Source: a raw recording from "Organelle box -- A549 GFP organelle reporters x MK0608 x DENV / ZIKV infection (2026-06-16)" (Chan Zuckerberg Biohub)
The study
Live A549 human lung adenocarcinoma cells carry one GFP organelle marker and one mCherry virus reporter. Wells are uninfected or infected, with the antiviral MK-0608 (an inhibitor of viral genome replication) or its solvent DMSO.

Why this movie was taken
It is one of 9 fields of well A4, uninfected with DMSO, the vehicle control for the Zika and drug wells. Fields may overlap and are not independent replicates. Top left: GFP-SEC61B (endoplasmic reticulum). Top right: label-free phase, one plane. Bottom left: mCherry pAL17, a ZIKV translocation sensor; from general knowledge, not the record, such sensors are anchored in the endoplasmic reticulum and enter the nucleus when cut by viral protease. Bottom right: merge, GFP green, mCherry magenta. Spinning-disk confocal; 4 frames at 0, 6, 12 and 18 h after the first frame; 0.353 µm per pixel. GFP is a maximum projection that may miss part of the cells' depth. Fluorescence is reduced in size, with fixed contrast, gamma 0.7 and possible saturation; bleaching, drift and focus are uncorrected. Cells can move, divide or detach unseen between frames.

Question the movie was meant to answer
Without virus or drug, how do the endoplasmic reticulum marker, the sensor's distribution and the cells look over 18 h, and does anything change?

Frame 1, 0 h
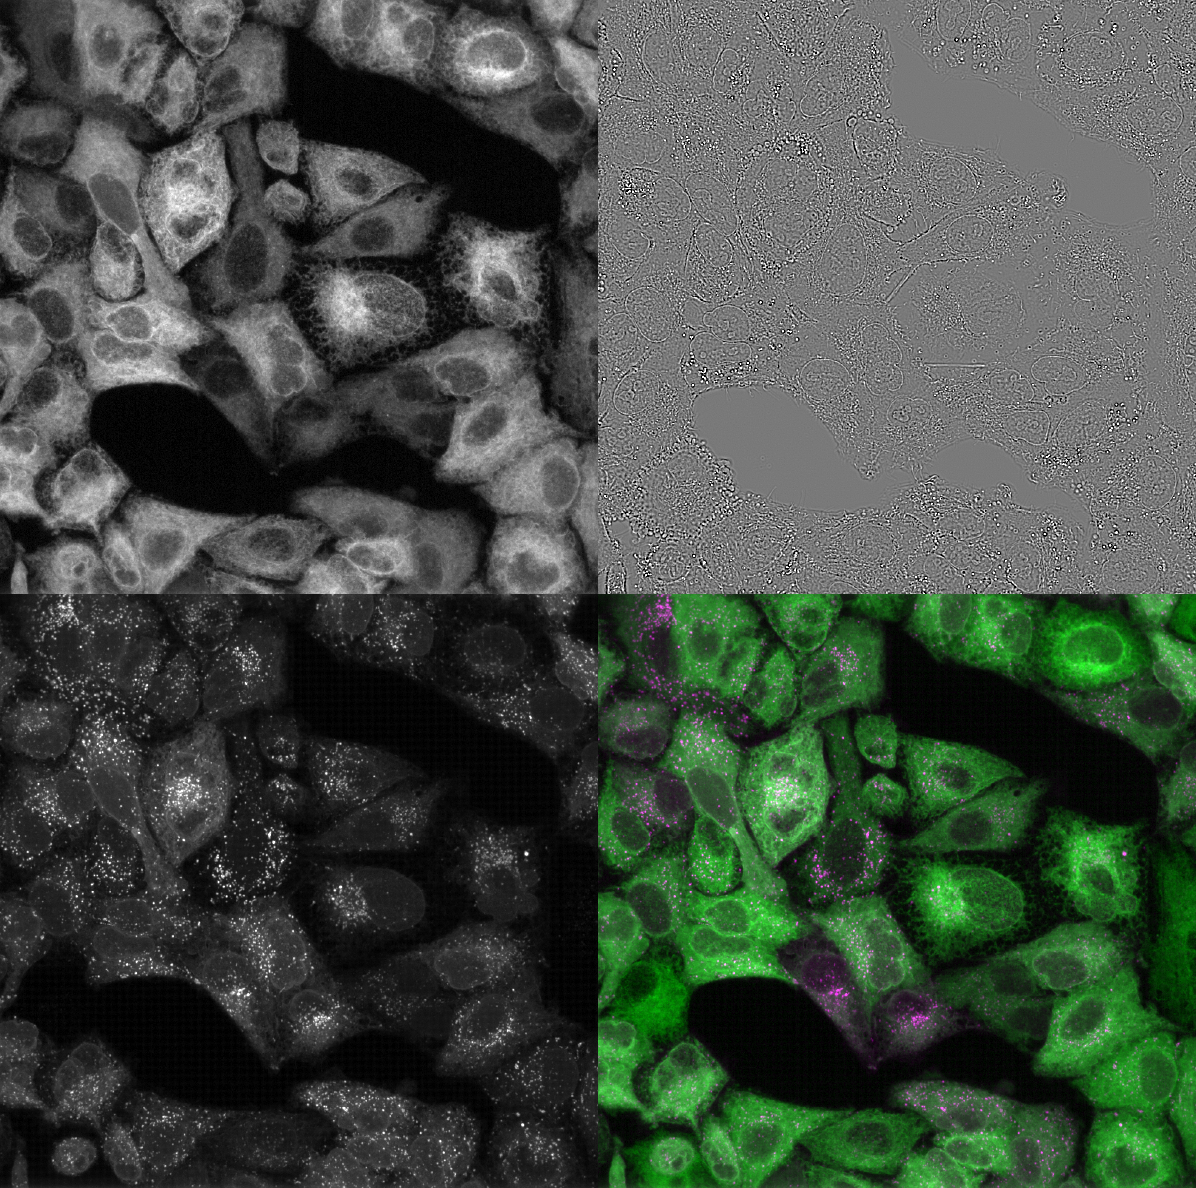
These A549 cells form a patchy epithelial sheet, and each carries its own endoplasmic reticulum (ER), the membrane network where secretory and membrane proteins are made. SEC61B, a subunit of the ER's protein-import channel, traces that network: it rims nuclei, is dense beside them, and spreads into a lacy mesh in the thin margins of the flattest cells. This continuity between nuclear envelope and peripheral ER suggests an intact organelle. Marker level varies widely between neighbours, probably reflecting unequal expression.

Flaviviruses are known to remodel ER membranes for replication, and their protease should free the sensor's mCherry to enter nuclei. With no virus here, the movie tests how stable both readouts are on their own.

At the start, most nuclei are no brighter in mCherry than their cytoplasm, as expected for uncleaved sensor. Yet the sensor is not purely reticular: a faint diffuse or ER-like signal accompanies many bright puncta, often clustered beside the nucleus. These may be lysosomes, where mCherry resists degradation, or sensor aggregates; no marker here decides. Two low-SEC61B cells between the lower gaps look sensor-rich in the merge, partly because their GFP is weak. Most cells are spread and attached, some apparently with two nuclei, and bare spaces leave room to migrate and divide.

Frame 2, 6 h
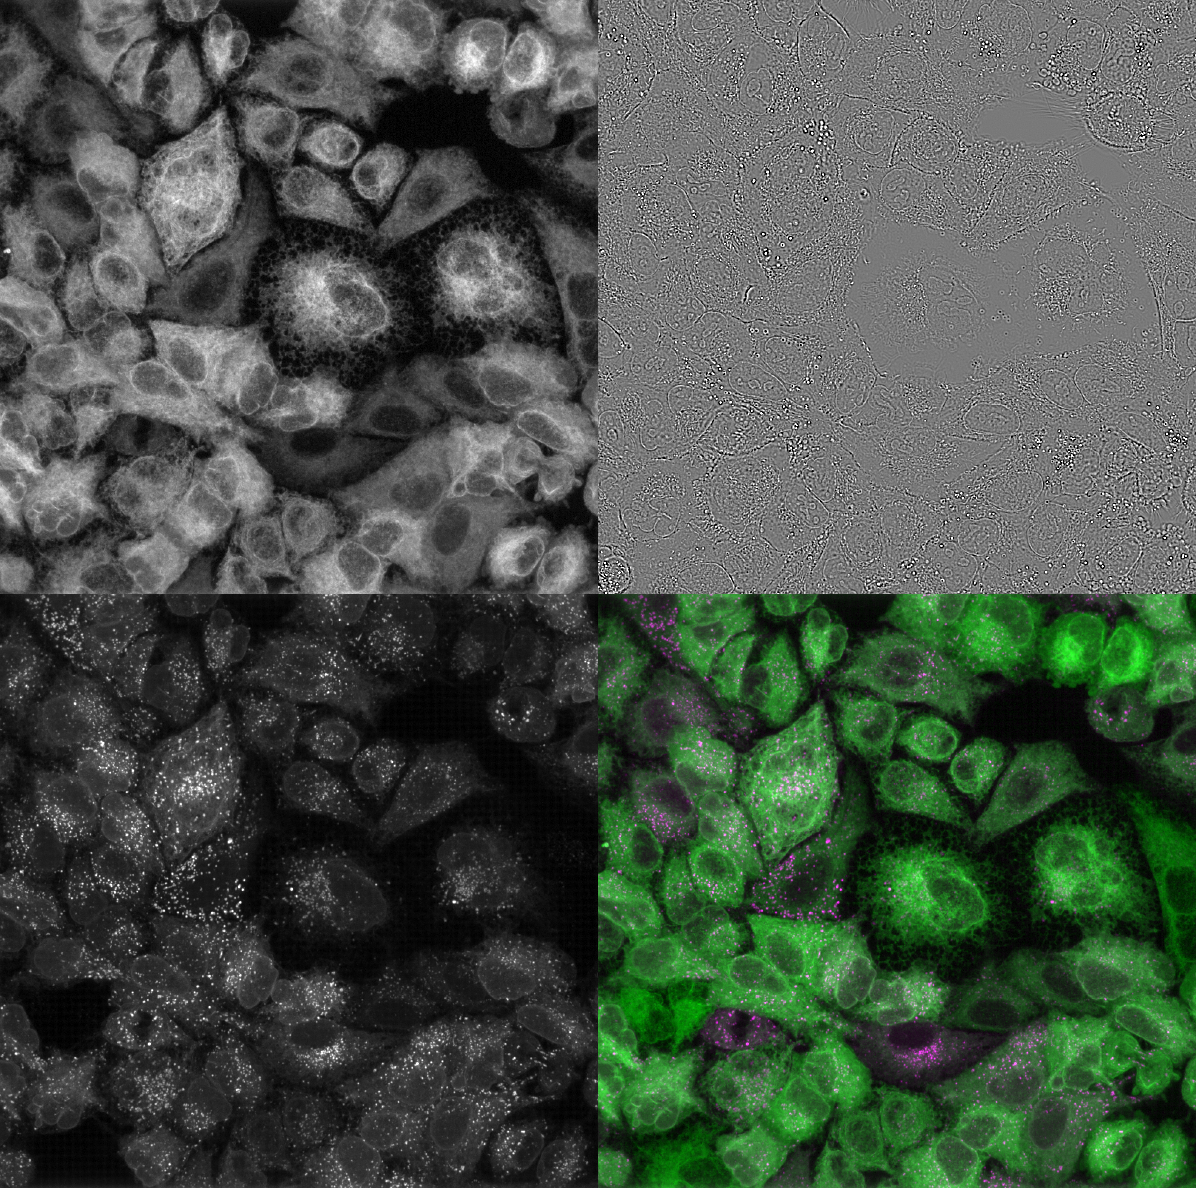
The sheet is closing its gaps. Cells have spread or moved across both lower bare areas and the upper one has shrunk, so bare ground falls from about 14% to 4% of the field, as expected of migratory A549 cells with free edges. Division adds cells too. One low-SEC61B, sensor-rich cell appears to be in metaphase: a bar about 12 by 5 µm across its middle excludes both ER and sensor, as aligned chromosomes should, since ER is kept out of the spindle region in mitosis (PMC9066052). A dim cell in the upper gap has rounded up on retraction fibres around a similar dark patch, so it is probably in mitosis as well. Beside it, the very bright SEC61B cell is replaced by two similarly bright, compact cells with a cleft between them, likely its daughters.

The two flattest cells have extended broader margins, nearly featureless in phase, and their ER fills these with a wide polygonal mesh while staying dense around the nucleus. The ER probably expands with the spreading cell along microtubules, so an open mesh here reflects cell shape rather than infection.

The sensor keeps its puncta and shows no clear nuclear accumulation. The other low-SEC61B, sensor-rich cell now lies apart from the dividing one, stretched across former bare space. Some SEC61B-positive cells have almost no sensor signal, so not every cell can report.

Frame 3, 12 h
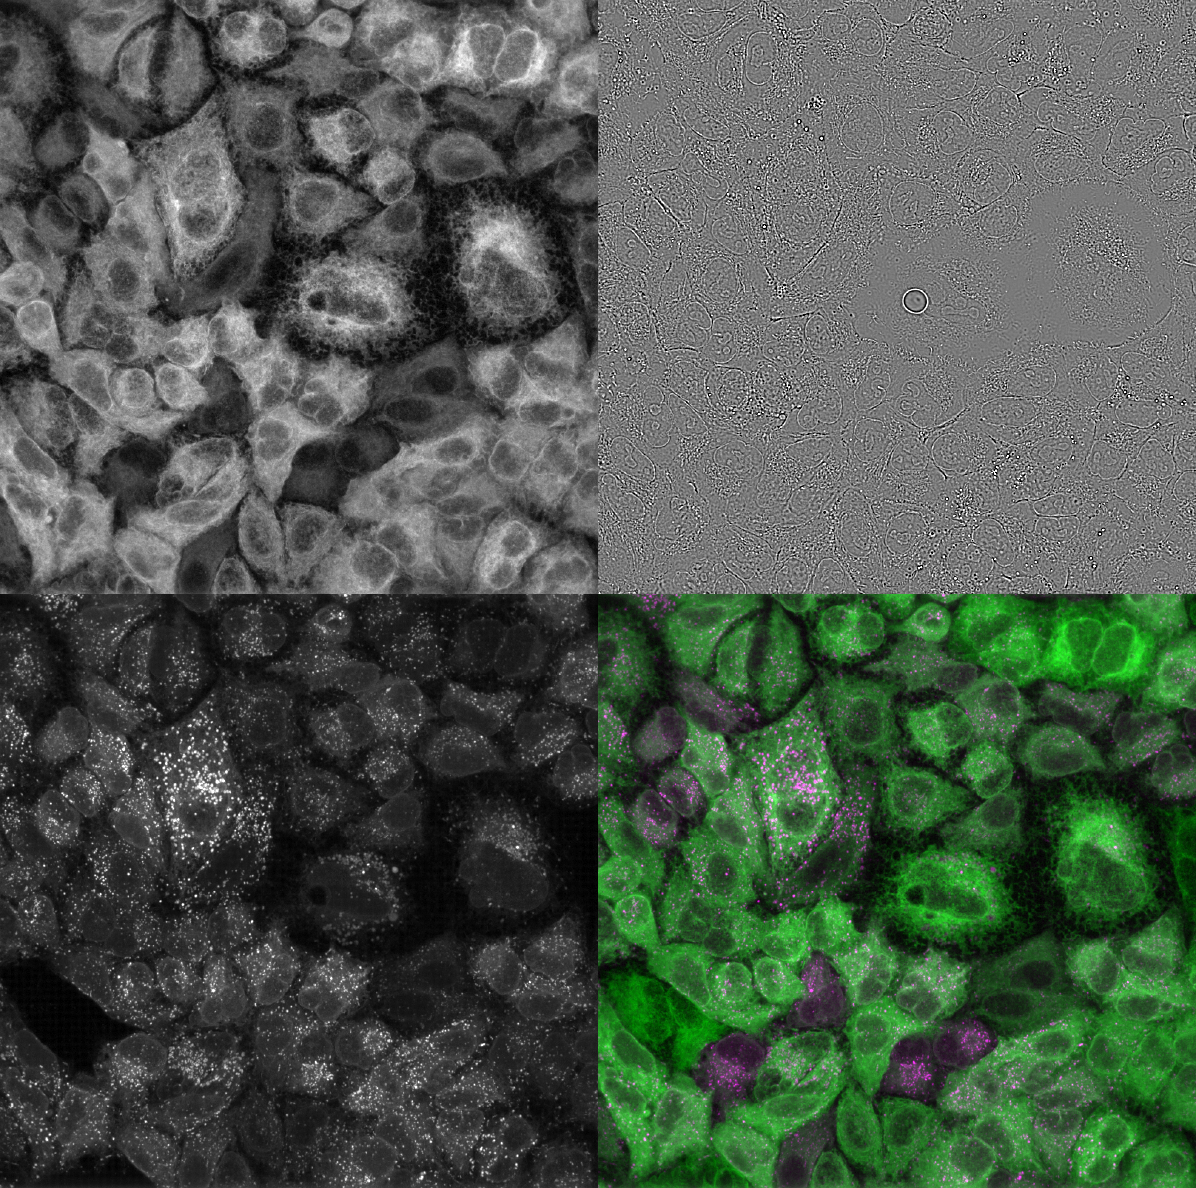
The sheet has become nearly confluent: cells now occupy the upper gap, through spreading, migration and division. Two dim cells sit where the rounded cell was, probably its daughters. The very bright SEC61B pair stays together but has flattened, its nuclear envelopes now crisp, which fits daughters re-spreading after mitosis. Low-SEC61B, sensor-rich cells now number about four: two near the former metaphase cell, and an adjacent pair where the stretched cell lay. Both cells probably divided, passing on their weak marker expression.

ER shape still follows cell shape. As neighbours crowd in, the left flat cell's dense ER becomes more compact, with a narrower mesh around it. Beside or over its nucleus, a round body about 8 µm wide excludes both SEC61B and sensor and is refractile in phase, probably a vacuole or engulfed material.

In the large angular cell, sensor puncta have become brighter and nearly doubled in mean area, perhaps through lysosomal accumulation or aggregation. Puncta elsewhere keep their size and brightness, so the change belongs to this cell rather than to whole-field focus. Nuclei still show no clear mCherry enrichment, so punctum brightness alone does not indicate protease cleavage.

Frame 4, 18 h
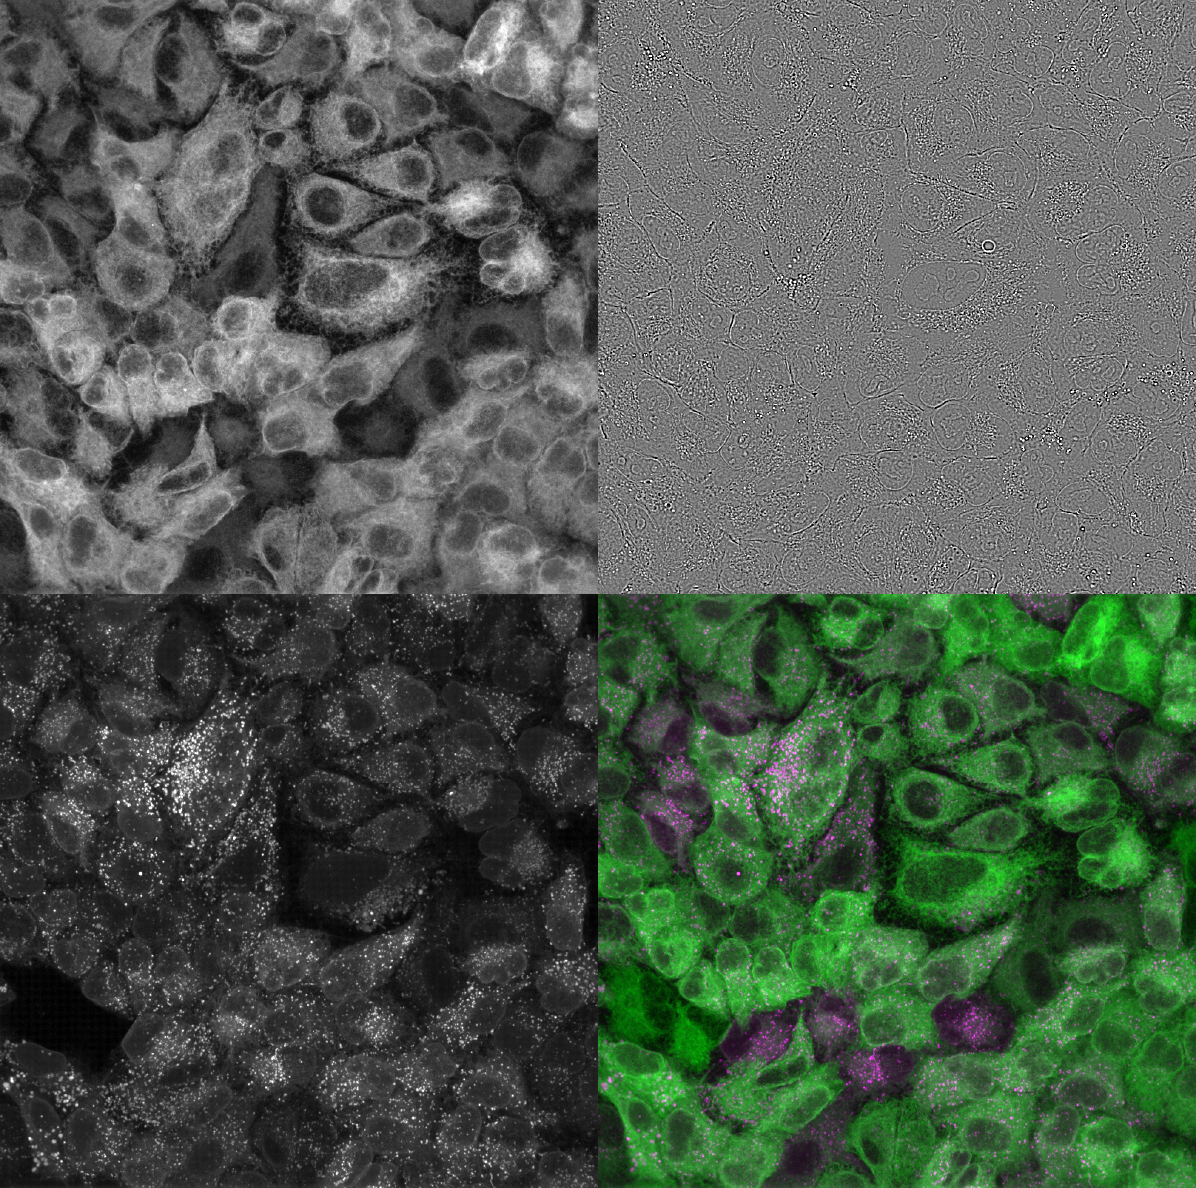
The sheet keeps rearranging near confluence. The right flat cell is gone, and two compact cells with bright, dense ER lie in its place, probably its daughters, with mitosis missed between frames. Their nuclear envelopes are lobed or divided into several bodies. The flat cell's own nucleus was large and budded in earlier frames, so the lobes may be an older trait of a large, possibly polyploid line rather than a fresh division error; a neighbour moving in is also possible. Open ER mesh persists beside them.

The left flat cell remains, its margin narrower where wedge-shaped neighbours press in. The round body has left its ER. A refractile ring about half as wide now lies over a wedge-shaped neighbour, so whether this is the same object, and whether it was ever engulfed, is uncertain. The very bright pair has moved further apart, each cell with its own dense ER.

In the large angular cell, sensor puncta now gather on one side of the nuclei, consistent with mobile compartments being repositioned. Across cell-covered ground, median sensor signal is about 40% above the start and SEC61B about 20%, perhaps because crowded cells are thicker or sensor accumulates. Yet sampled nuclei remain dimmer than surrounding cytoplasm in mCherry, typically at 0.7 of its level. Cell shape, ER density and puncta thus vary without virus, while the nuclear readout stays essentially negative.

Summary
These A549 cells behave as a healthy, growing epithelial sheet. At 0 h, SEC61B traces a continuous ER from nuclear envelope to peripheral mesh, and bare gaps take up about 14% of the field. By 6 h, cells have crossed the lower gaps, and the two flattest cells have spread, opening a wide mesh of ER tubules in their thin margins. One cell is in apparent metaphase at 6 h and another, rounded on retraction fibres, is probably mitotic. By 12 h, the upper gap is filled and the sheet is nearly confluent, through spreading, migration and division. By 18 h, crowding has narrowed the left flat cell's margin, and two compact cells occupy the right flat cell's place, probably its daughters.

The sensor should stay tethered to the ER until viral protease cuts it. Here it remains a faint cytoplasmic signal with many puncta, without clear nuclear accumulation. Puncta brighten and enlarge in the large angular cell by 12 h and gather beside its nuclei by 18 h, so puncta can change without virus.

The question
Largely answered for these cells. All four frames show an intact, varied ER whose layout follows cell shape, a sensor without obvious nuclear enrichment, and an attached sheet that becomes denser. What changes is crowding (0 to 12 h), ER mesh width in flat cells (6 to 18 h), puncta in the angular cell (12 and 18 h) and overall sensor level: median mCherry over cell-covered ground rises about 40% in 18 h, and SEC61B about 20%. Two other fields of the well show the same trends. Crowded, thicker cells or sensor build-up could explain them, so total mCherry is a poor infection readout.

Sampled nuclei have about 0.9 of the surrounding cytoplasm's mCherry at 0 h and 0.7 at 18 h. In a Zika-infected, DMSO-treated field from the same experiment, the brightest nuclei typically reach about three times their surroundings at 12 h and six at 18 h, so translocation like that would have been seen here. Low-level cleavage or a few positive cells could still be missed. Six-hour gaps hide most divisions and any deaths. Fields of one well are not independent replicates, and without an untreated comparison the movie cannot isolate any effect of DMSO.

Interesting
1. In the large angular cell, which appears to have two nuclei, sensor puncta become brighter and nearly double in mean area between 6 and 12 h, while puncta elsewhere stay the same. Lysosomal build-up of mCherry or sensor aggregation could explain this; whole-field focus cannot. The change is clear, its cause unknown. mCherry is known to persist in lysosomes (PMC3931630). LysoTracker or LAMP1 staining, with and without bafilomycin, would test it.

2. The two cells replacing the right flat cell at 18 h have lobed or multiple nuclear bodies, and that flat cell's nucleus was already budded earlier. A large, possibly polyploid cell may pass on an irregular nucleus, or divide imperfectly again. The nuclear shape is reasonably clear, the lineage less so. A DNA dye imaged every 5 to 10 minutes would show the division and any lagging chromosomes.

3. Marker expression is uneven: low-SEC61B, sensor-rich cells between the lower gaps go from two to about four, one of them caught in apparent metaphase at 6 h, while some SEC61B-positive cells have almost no sensor. These may be heritable subclones, and sensor-negative cells could pass as uninfected. The heterogeneity is clear, inheritance only probable. Lineage tracking, sorting and regrowth would test inheritance; viral antigen staining after infection would reveal missed cells.

